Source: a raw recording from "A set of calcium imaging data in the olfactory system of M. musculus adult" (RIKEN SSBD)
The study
In vivo two-photon GCaMP imaging of the adult mouse olfactory system (sensory neurons, their axon terminals in glomeruli, mitral/tufted cells), comparing activity during nasal airflow and during odors at several dilutions.

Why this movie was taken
It is the blank (no odor, inferred from the file name) of a concentration series whose other listed trials use valeraldehyde (1:2700, 1:900, 1:300) and benzaldehyde (1:2700). A living, tracheotomized mouse receives artificial sniffing, one cycle per 0.6 s (inferred). GCaMP3 reports calcium in mitral/tufted cells of the olfactory bulb; that these are dendrites in glomeruli is inferred. Both panels show the same 437 x 24 µm strip, 0.66 µm per pixel. Top: fluorescence in gray, fixed contrast, lightly smoothed. Bottom: dF/F against the mean of 48-53 s, 4 µm blur: black no change, red +30%, yellow +80%, white +150% or more, blue -25%, cyan -50%. 207 frames, 0.106 s apart, each the mean of 3 scans, cover 48.0-69.9 s of a 73 s recording. Stimulus and sniff times are not recorded; odor trials start at about 55 s (inferred). No motion or bleaching correction; detector offset not subtracted.

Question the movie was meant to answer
Without odor, does the calcium signal change along the strip during artificial sniffing, and if so where and when?

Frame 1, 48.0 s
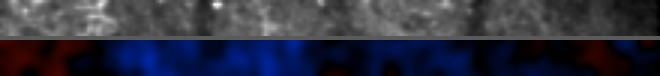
The strip crosses the olfactory bulb, probably through several neighbouring glomeruli, where mitral and tufted cells spread their apical dendritic tufts. Each glomerulus collects axons of sensory neurons expressing one odorant receptor. Their glutamate depolarizes the tufts, and calcium enters through NMDA receptors and voltage-gated channels, brightening GCaMP3. Juxtaglomerular interneurons restrain this excitation. Many sensory neurons are also known to respond to airflow pressure, so sniffing clean air can drive some glomeruli. This blank trial asks whether artificial sniffs, likely one per 0.6 s, do so here, and whether neighbouring glomeruli keep the same timing.

The dendrites are at resting-level fluorescence with no strong activation. Textured neuropil, densest with bright processes near one end, is interrupted by dark gaps that could be vessels or borders between glomeruli. Calcium is modestly below its 48-53 s average through much of the central neuropil, while the brightly labelled end sits slightly above its own. These territories are therefore not at the same point in their fluctuations, perhaps because glomeruli follow sniffs with different phases. One frame cannot separate that from slow spontaneous activity or tissue motion. Small deviations at the dim opposite end are less trustworthy, because few photons make the ratio noisy.

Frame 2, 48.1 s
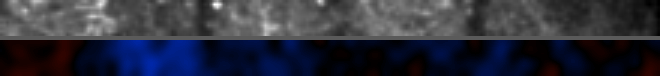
The dendritic territories on either side of the dark gap nearest the brightly labelled end have parted ways. Beyond the gap, the central neuropil has climbed about half way back to its 48-53 s average. The territory between the gap and the bright end sinks slightly further, to about 12% below, and its deficit stops almost exactly at the gap. That match supports the gap being a border between glomeruli, since tufts within one glomerulus share receptor input and should rise and fall together.

The rise took about 0.1 s, fast enough for calcium entering at the start of a sniff-driven depolarization, with the neighbour probably lagging or still decaying. GCaMP3 falls more slowly than it rises. However, the change is small and rests on one frame step, so noise or slight axial movement of the tissue could also produce it. Only repetition at about 0.6 s would tie it to sniffing. The bright end remains only slightly above its average.

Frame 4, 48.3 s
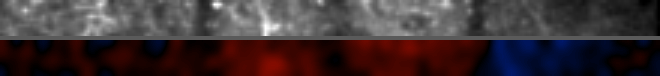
Calcium in the central dendritic tufts keeps climbing, and their neighbours follow different courses. The two central territories pass their 48-53 s average together and reach about 9% above it, up to about 17% around a bright process that is probably a dendrite. The territory between the first gap and the bright end starts rising about one frame later and only regains its average by 48.3 s, which supports the earlier idea that it lags. Across the second dark gap, tufts in the dim territory lose calcium while the centre gains it, sinking from near average at 48.0 s to about 5% below, so this gap probably marks another glomerular border.

A rise lasting some 0.2-0.3 s, with separate timing in each territory, fits excitation within a single sniff that reaches each glomerulus with its own delay, set perhaps by receptor sensitivity to airflow and by local inhibition. Bulk sideways motion explains this poorly because the gaps hold their positions, but fine processes change in sharpness, so a small focus shift could contribute. Whether this is sniff-locked still depends on repetition.

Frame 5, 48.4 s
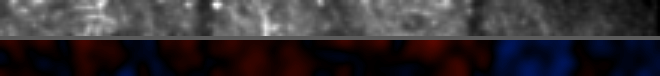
Central tufts lose most of their brief rise within one frame, falling from about 9% above average to only 2-3% above it. Weak excess persists around the bright process and near the second gap, while the neuropil between them is back at its average. The territory beyond that gap stays about 4% low, and the far dim end slips slightly below average too. Between the first gap and the bright end, tufts show only a patchy mixture of small rises and dips.

If this is a sniff response, receptor input has probably paused and calcium is being pumped out, with local inhibition cutting excitation short. The speed is not a strong objection: at body temperature calcium leaves purified GCaMP3 with a half-time near 0.13 s (off rate 5.3 per second, PMC4630588), and resting tufts also hold some calcium-bound indicator, so a fall of 6% of total fluorescence in 0.1 s is possible. A slight focus shift from tissue pulsation, or noise, could still contribute. The excitation and inter-glomerular lag proposed at 48.3 s still need repetition.

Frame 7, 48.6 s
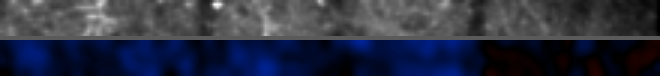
Calcium has fallen below average in the dendritic tufts from the brightly labelled end to the second gap, while the dim territory beyond that gap has recovered. The first group drops to about 5-7% below its average over two frames, most of it in the first. Across the gap, tufts that were low at 48.4 s are back at average. This opposite course sharpens the case for the second gap as a border between glomeruli with different timing, perhaps because their receptor neurons respond at different sniff phases.

The central tufts were also low at 48.0 s, so a trough returning after about 0.6 s is a first hint of sniff locking, though one cycle proves little. Tufts on both sides of the first gap fell together, so this drop does not separate them, but their staggered rise at 48.1-48.3 s still does. Tissue tilting with each pulse or sniff could produce opposite changes, although it would more likely grade along the strip than switch at a gap.

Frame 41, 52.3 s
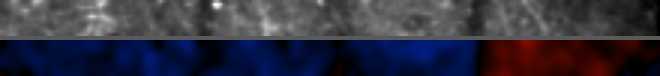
The dendritic tufts are cycling rather than drifting. After about six cycles they are back in the state seen at 48.6 s, with no sustained activation. The central tufts are about 8% below average at 51.6 s, 6-8% above by 51.9 s and 6-7% below again by 52.3 s. This repeats the 48.0-48.6 s course. The repetition over these cycles fits 0.60 s, so sniff locking is now considerably more likely.

Each territory keeps its own timing. The two central territories rise and fall first and almost together, tufts between the first gap and the bright end lag by a few hundredths of a second, and the bright end follows about 0.1 s after the centre with a weaker swing. Across the second gap the tufts run nearly opposite, dipping as the centre peaks and reaching about 8% above average as it troughs.

Probably airflow-sensitive receptor neurons excite each glomerulus at a different sniff phase, shaped by local inhibition. Timing is shared throughout a territory and changes at its borders, which a sniff-locked or breathing-locked focus shift would not easily produce, though such shifts could add to the signal.

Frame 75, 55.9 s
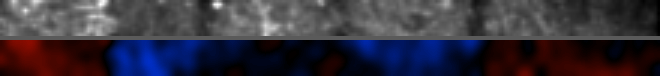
Two glomeruli have moved from weak cycling to a clear response, one after the other. Tufts beyond the first gap start low at 55.2 s, average about 24% above baseline at 55.4 s, near 40% at the bright process, and are back at average by 55.8 s. Bright-end tufts stay low until 55.4 s, average about 20% above at 55.7 s and remain about 8% up now. The tufts between them stay about 10% below average throughout, with a sharp edge against the bright end, so a glomerular border probably lies there without a dark gap. They were already low at 55.2 s, before either neighbour rose. The tufts nearer the second gap rise only slightly, so the central tufts I grouped together probably span two glomeruli.

The onset falls at the usual odor time (inferred), so a pressure step from valve switching or trace odor in the line may be driving particular receptor neurons. Local inhibition, or weaker input, could hold the middle tufts down, but as their dip came first, inhibition from these two neighbours cannot have started it. Such selective, staggered responses make focus shift a poor main explanation, and the 0.3 s fall is compatible with GCaMP3 at body temperature. One cycle cannot show whether the response persists.

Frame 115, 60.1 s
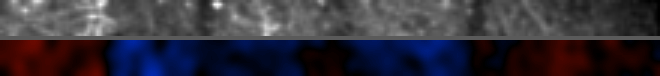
The bright-end glomerulus is still responding some seven cycles later, now as a sniff-like rhythm on a raised baseline. Its tufts average about 15% above baseline between 56 and 59 s, with peaks near 23%. In the latest cycle they peak near 19% at 59.8 s and are back at a trough of about 7% by 60.1 s. Tufts beyond the first gap gave their large response in one cycle only: their next peak, at 56.1 s, was about 6%, and they now reach about 11%, 0.1 s before the bright end. That suggests a brief drive at onset, or receptor adaptation or growing inhibition. Toward the second gap, tufts barely exceed average, and beyond it they still run nearly opposite.

The tufts between the bright end and first gap are 6-10% below average through the latest cycle. They have been low since 55.1 s except at 59.2 s, when one cycle carried them about 9% above. Either their sensory input has dropped or interneurons suppress it, but not continuously; the sharp border argues against general bleaching. A brief valve pressure pulse alone now seems an unlikely cause of the sustained response. Lastingly altered airflow, trace odor or a slow change in bulb state fits better, while a lasting focus shift could still bias the baselines.

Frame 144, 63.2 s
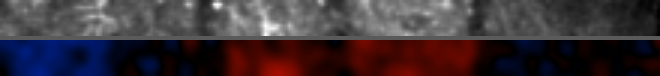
The altered state after about 55 s has largely ended, and the territories are back to cycling without a sustained response at the bright end. The change came in two steps. At 61.4-61.6 s, tufts before the first gap, held mostly low since 55.1 s, abruptly swung to about 13% above average, and tufts nearer the second gap rose to the same level. The bright end stayed about 10% up through these cycles, lost its raised baseline only after about 62.3 s, peaked at 10% at 62.8 s and sank about 8% below average by 63.2 s. Its neighbours therefore recovered while it was still active, so they were probably not released by its quietening.

A common cause ending near 61.3 s, such as a change in airflow or trace odor, fits better, with the bright end outlasting it. Bleaching or a permanent focus shift would not reverse. Tufts nearer the second gap now respond most, reaching about 16% at 62.7-62.8 s and troughing only near average, perhaps a rebound from inhibition or an off-response. The timing order survives: central tufts lead, the bright end follows by about 0.1 s, and tufts beyond the second gap run roughly opposite. Sniff-timed input, possibly with some rhythmic tissue movement, therefore outlasts the change in response strength.

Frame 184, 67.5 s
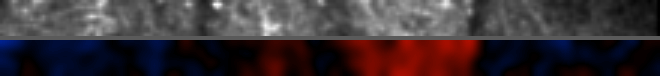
The sniff-timed rhythm continues, but its strength has shifted away from the bright end. Tufts nearest the second gap still respond most, reaching about 17% above average at 66.9 s, troughing at average at 67.2 s and rising again to about 14% by 67.5 s. Tufts just beyond the first gap swing from about 11% above to 7% below average, so these two glomeruli keep cycling together. Beyond the second gap, the weak opposite course persists.

Bright-end tufts, which peaked above average at 62.8 s and briefly again at 63.8 s, have stayed mostly below it since about 65.2 s, without a clear peak following the centre. Their neighbours before the first gap alternated strong and weak cycles, with peaks near 12% at 63.4, 64.6 and 65.6 s, but since 66 s they have cycled mostly below average. Both being low again argues against a quieter bright end releasing its neighbour from inhibition, and 63.2 s was not a full return to the starting state. Receptor adaptation or lingering inhibition could explain this. Uniform bleaching cannot, though slow tissue tilt might.

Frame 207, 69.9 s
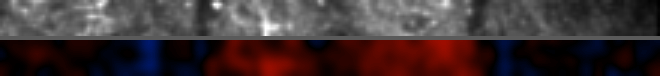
The sniff-timed rhythm persists to the end, but its strength has again shifted between glomeruli. Tufts before the first gap, mostly low at 67.5 s, gave two strong cycles, reaching 11-13% above average at 68.1-68.2 and 68.6 s, then lapsed to 3-9% below from 69.0 s. Tufts nearest the second gap still reach about 14% at 69.4 s, and those just beyond the first gap about 10%, closer to them than at 66.9-67.5 s. Both sink below average by 69.6 s, so the second-gap tufts have lost their raised trough. The next rise starts beyond the first gap at 69.8 s and is followed within a frame by the second-gap tufts, much as before. Tufts across the second gap peak during the central trough, at 69.6-69.7 s.

Bright-end tufts fell to about 10% below average at 68.0 s, then climbed back to reach or slightly exceed it at 68.8 and 69.8 s, so their suppression at 67.5 s was not lasting. Adaptation and local inhibition probably reweight a steady airflow input. Without odor, then, calcium does change along the strip, about every 0.6 s. Rhythmic focus shifts may add to it, but hardly explain why neighbouring glomeruli strengthen and weaken separately.

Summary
Each glomerulus gathers sensory axons of one receptor type, whose glutamate raises calcium in mitral/tufted tufts while interneurons limit it. The strip holds five territories of roughly glomerular width, each changing as a unit with sharp borders. GCaMP3 showed two processes. First, calcium cycled every 0.60 s, probably paced by the artificial sniffs: about 15% from trough to peak in the two central territories, less elsewhere. The central tufts led almost together, the bright end followed by about 0.1 s, and tufts beyond the second gap ran nearly opposite. Second, the balance between glomeruli changed from about 55.2 s. Tufts beyond the first gap rose to 24% for one cycle at 55.4 s, and the bright end rose at about 55.5 s to peaks of 20-24%, staying raised until about 62.4 s. It then often dipped below average until about 68 s and recovered by 69.9 s. Its neighbours before the first gap were low from 55.1 s, apart from one strong cycle at 59.2 s, and recovered at 61.5 s. Tufts nearer the second gap stepped up at 61.4 s and stayed the most responsive. Receptor adaptation and local inhibition probably shaped these shifts. These sizes are territory averages and include the detector offset, so true fractional changes are probably larger.

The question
Largely answered. Calcium changes along the strip in a trial labelled blank by inference. The 0.60 s cycling runs through the whole recording, with timing that differs between territories. The order and near-opposite phase recur before odor onset in four odor trials of the series, so each glomerulus has a stable phase. Sniff times were not recorded, so locking to sniffs rests on the period and this repeatability. Sideways motion stays below about 0.5 µm, timing switches at territory borders, and the falls are compatible with GCaMP3 at body temperature (off rate 5.3 per second, PMC4630588), so focus shifts are at most a contributor. The 55-61 s change coincides with the window in which the odor trials respond, about 55.2 to 61.2 s. It is therefore probably tied to odor delivery, through trace odor, altered airflow or a mislabelled trial, rather than to sniffing alone.

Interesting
1. The bright end responds for about 7 s, then undershoots for about 5 s. The same glomerulus rises about 120% to benzaldehyde 1:2700 and also undershoots afterwards, so trace benzaldehyde in the line is a plausible guess. I am confident of the time course, not its cause. Repeating blanks with the odor line disconnected, while recording nasal pressure, would test it.

2. Tufts beside the bright end were mostly about 8% below average from 55 to 61 s. Inhibition driven by the bright end is unlikely to be the main cause: they dipped before it rose, recovered while it was still active, and fell about 17% with valeraldehyde 1:2700, when the bright end itself fell at onset. Inhibition from other glomeruli or reduced sensory input remain possible; in other mouse work, strong lateral inhibition came from a few scattered glomeruli (PMC6367436). Confidence is moderate. Blocking GABA receptors locally, or imaging receptor axons alongside, would separate inhibition from lost input.

3. Tufts across the second gap cycle nearly opposite to the centre, about 0.25 s apart, in all five trials. They probably receive input, or inhibition, at another sniff phase; tissue tilt fits the abrupt switch at the gap poorly. Confidence in the pattern is high, in the cause low to moderate. Changing sniff rate, pausing sniffs and imaging a calcium-insensitive fluorophore would distinguish these.

